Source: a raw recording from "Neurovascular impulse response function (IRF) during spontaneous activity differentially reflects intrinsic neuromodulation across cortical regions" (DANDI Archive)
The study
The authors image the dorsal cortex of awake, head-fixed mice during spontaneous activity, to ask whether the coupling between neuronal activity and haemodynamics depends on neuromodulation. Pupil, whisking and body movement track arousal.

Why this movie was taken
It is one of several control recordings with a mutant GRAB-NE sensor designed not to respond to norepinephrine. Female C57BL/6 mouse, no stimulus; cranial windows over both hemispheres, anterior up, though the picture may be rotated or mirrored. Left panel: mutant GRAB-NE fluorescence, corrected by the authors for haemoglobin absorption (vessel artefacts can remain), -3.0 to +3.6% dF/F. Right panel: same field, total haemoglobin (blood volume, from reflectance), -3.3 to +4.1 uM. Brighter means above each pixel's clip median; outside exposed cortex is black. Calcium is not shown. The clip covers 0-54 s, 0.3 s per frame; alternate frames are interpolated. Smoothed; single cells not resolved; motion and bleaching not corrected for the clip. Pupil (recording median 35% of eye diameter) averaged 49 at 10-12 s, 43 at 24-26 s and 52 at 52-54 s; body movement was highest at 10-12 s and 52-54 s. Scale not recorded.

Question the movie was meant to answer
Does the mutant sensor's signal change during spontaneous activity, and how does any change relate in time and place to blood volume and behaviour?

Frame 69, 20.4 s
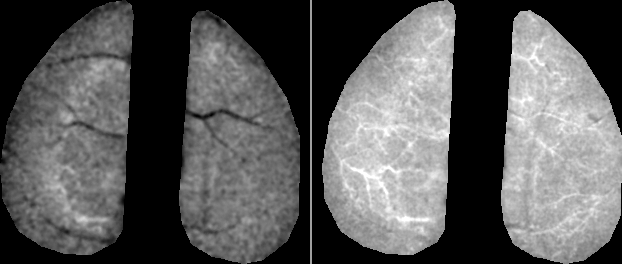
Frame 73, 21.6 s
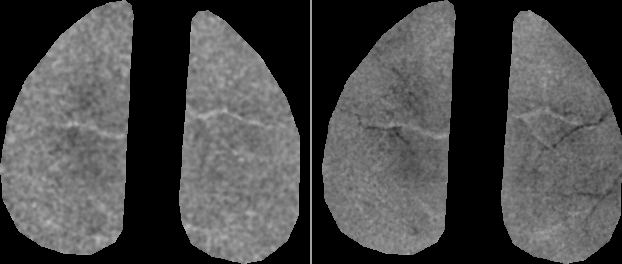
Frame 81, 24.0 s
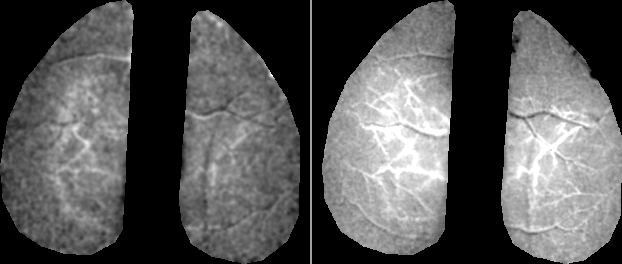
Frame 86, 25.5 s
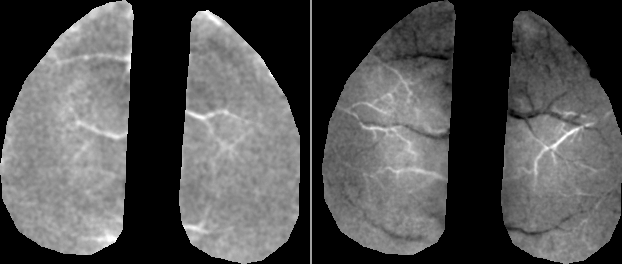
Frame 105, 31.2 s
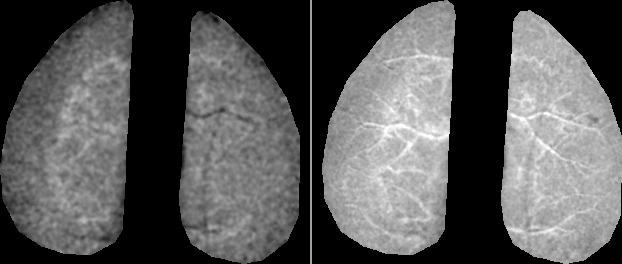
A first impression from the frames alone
Arterial filling starts in the distal medial branches and ends in the lateral feeders. At 23.4 s a few medial branches fill first. At 24.0-24.6 s the medial branches are the widest and brightest. By 26.1-26.4 s the excess survives only in the lateral feeding branches. The wave thus runs from the medial, probably downstream, end toward the feeders over about 2-3 s. The 48 s response starts with medial branches too, although its 47.7 s frame is interpolated. A pressure surge should appear first in, or equally along, the feeders. Conducted upstream dilation is known from other work. What is unusual is seeing a candidate case across whole arterial trees in both hemispheres after a spontaneous bout. Calling it conducted dilation is inference, because diameter and flow direction are not measured.

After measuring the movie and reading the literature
One brain artery tree empties last at its trunk
After a resting mouse moved, its surface brain arteries filled almost together, and in one clearly measured tree the far twigs lost the extra blood before the thick lateral trunk that probably feeds them.

The tests this claim needs most could not be run: flow direction, vessel diameter, neural activity, and onset at 10 Hz. One that was run, the mean decay slope against quiet windows, did not support it (14% as low).

What is seen is narrower than the first reader's wave. When the mouse moved at about 22-24 s, its surface arteries filled and emptied within about three seconds. In the right hemisphere the lateral trunk kept 81% of its rise at 25.8 s and the far third 12%; without background subtraction, 64% and 28%. The frames show it. With subtraction 4 of 4 trees follow this order. Without it, one is clear, one modest, one tied and one reversed, because left medial tissue itself stays bright longer.

Which end feeds each tree is inferred. Width supports the assumed feeder in 2 of 4 trees and goes against it in 2 of 4. In the left posterior tree the later-emptying, wider end is medial, so 'medial to lateral' is not general.

Filling order is unproven. At 23.4 s the distal third is ahead as a fraction in 4 of 4 trees, but every step is below two noise standard deviations, and in grey levels the right trunk steps more. The brain was also moving.

Across 8 selected events in four movies the distal end is earlier in 23 of 28 tree-events by centroid, but 16 of 25 by decay. These are not independent. One event mean of 24 reached 3%, and it compares different peaks. The same mouse's other recording reverses two left trees in one event; a second mouse agrees on the left; a third does not.

Could processing have made it? For onset, yes: the clip takes single frames 0.6 s apart from 10 Hz data, so heartbeat and breathing can alias, alternate frames are interpolated, and peaks are clipped. Clipping also inflates the fraction left in the brightest bins. The right tree's decay is harder to explain this way, since both ends are read in the same frames and the absolute excess differs (46-62 versus 2 grey levels), but some motion remains at 25.8 s.

The plain reading is near-simultaneous dilation with the trunk relaxing after its twigs; its cause is untested. The nearest paper I opened, PMC7481125, shows evoked upstream spread in awake mice. What remains new is a decay order after a spontaneous bout, clear in one tree. The source paper was not found; its record does not mention this.

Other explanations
(1) Upstream conducted dilation from a medial active field, about 20%. For: distal-ahead fraction in 4 of 4 trees at 23.4 s; distal-earlier centroid in 23 of 28 tree-events. Against: onset steps all below 2 noise SD and opposite in grey levels in the right tree; taper supports the assumed feeder in only 2 of 4 trees.
(2) Background subtraction and display, about 10% as the main cause. Left medial tissue stays brighter longer (221, 189, 169, 121 versus lateral 183, 140, 126, 102 at 24.0-25.8 s), so subtracting it makes medial vessels seem to fade early. Explains left mid and left ant2, not the right tree.
(3) Ordered local neural activity: calcium is not shown in this mouse; untested.
(4) Pressure surge from the feeders, unlikely: no feeder-first onset resolved at 23.4 s. At 9.6 s far-lateral branches are bright before the medial field, but the distal right bins also peak at 9.6 s, so this bout does not decide.
(5) Medial supply (anterior cerebral artery): suggested by width for left posterior and not excluded for left ant2, which widens toward its medial end. If so, left ant2 empties first at its feeder.
(6) Motion: crude vein-edge term 1.19, 1.06, 0.88, -0.52, -0.72, -0.10 at 23.4-26.4 s: strongest at onset, not absent at 25.8 s.

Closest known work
Nearest opened: PMC7481125, awake mice, whisker stimulus; total-haemoglobin response travels from arteriole back to upstream pial artery at about 1.6 mm/s. Same: signal and awake mouse. Differs: evoked, averaged, one barrel field, onset rather than decay. Left as new here: only a decay order after a spontaneous bout, clear in one tree.
PMC12337775 (opened): endothelial gap junctions carry dilation more than 1 mm along arteries; about 4 mm/s with optogenetic drive; widefield haemoglobin imaging. Differs: visual or optogenetic drive.
PMC8270975 (opened): onset times highly variable across vascular compartments; fits the variability here.
PMC12361817 (opened): resting vasomotion by laser speckle; its introduction says about one third of cortical arterioles show propagating waves at rest, neighbours sometimes in opposite directions.
PMC10581232 (not available; title): spontaneous vasomotion propagates along pial arterioles in awake mice. By title the closest to the first reader's claim.
PMC11257831 (not available; title): travelling vasomotion waves.
PMC7556878 (not opened; abstract): locomotion drives arterial dilation.

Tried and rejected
Whole-clip lags: dominated by global swings. Raw half-rise times: below sampling. Even frames: interpolated. The 48 s onset: its 47.7 s frame is interpolated and 48.6 s is very bright across the medial field. Rho of -1 over five neighbouring bins as significance: bins are spatially smooth. Counting signs over tree-events as a test: not independent, paths and events selected, background confound shared. Quiet-window null: coarse, because quiet windows hold no bout. Width as feeder test: taken in the same bout, and against the assumption in 2 of 4 trees.

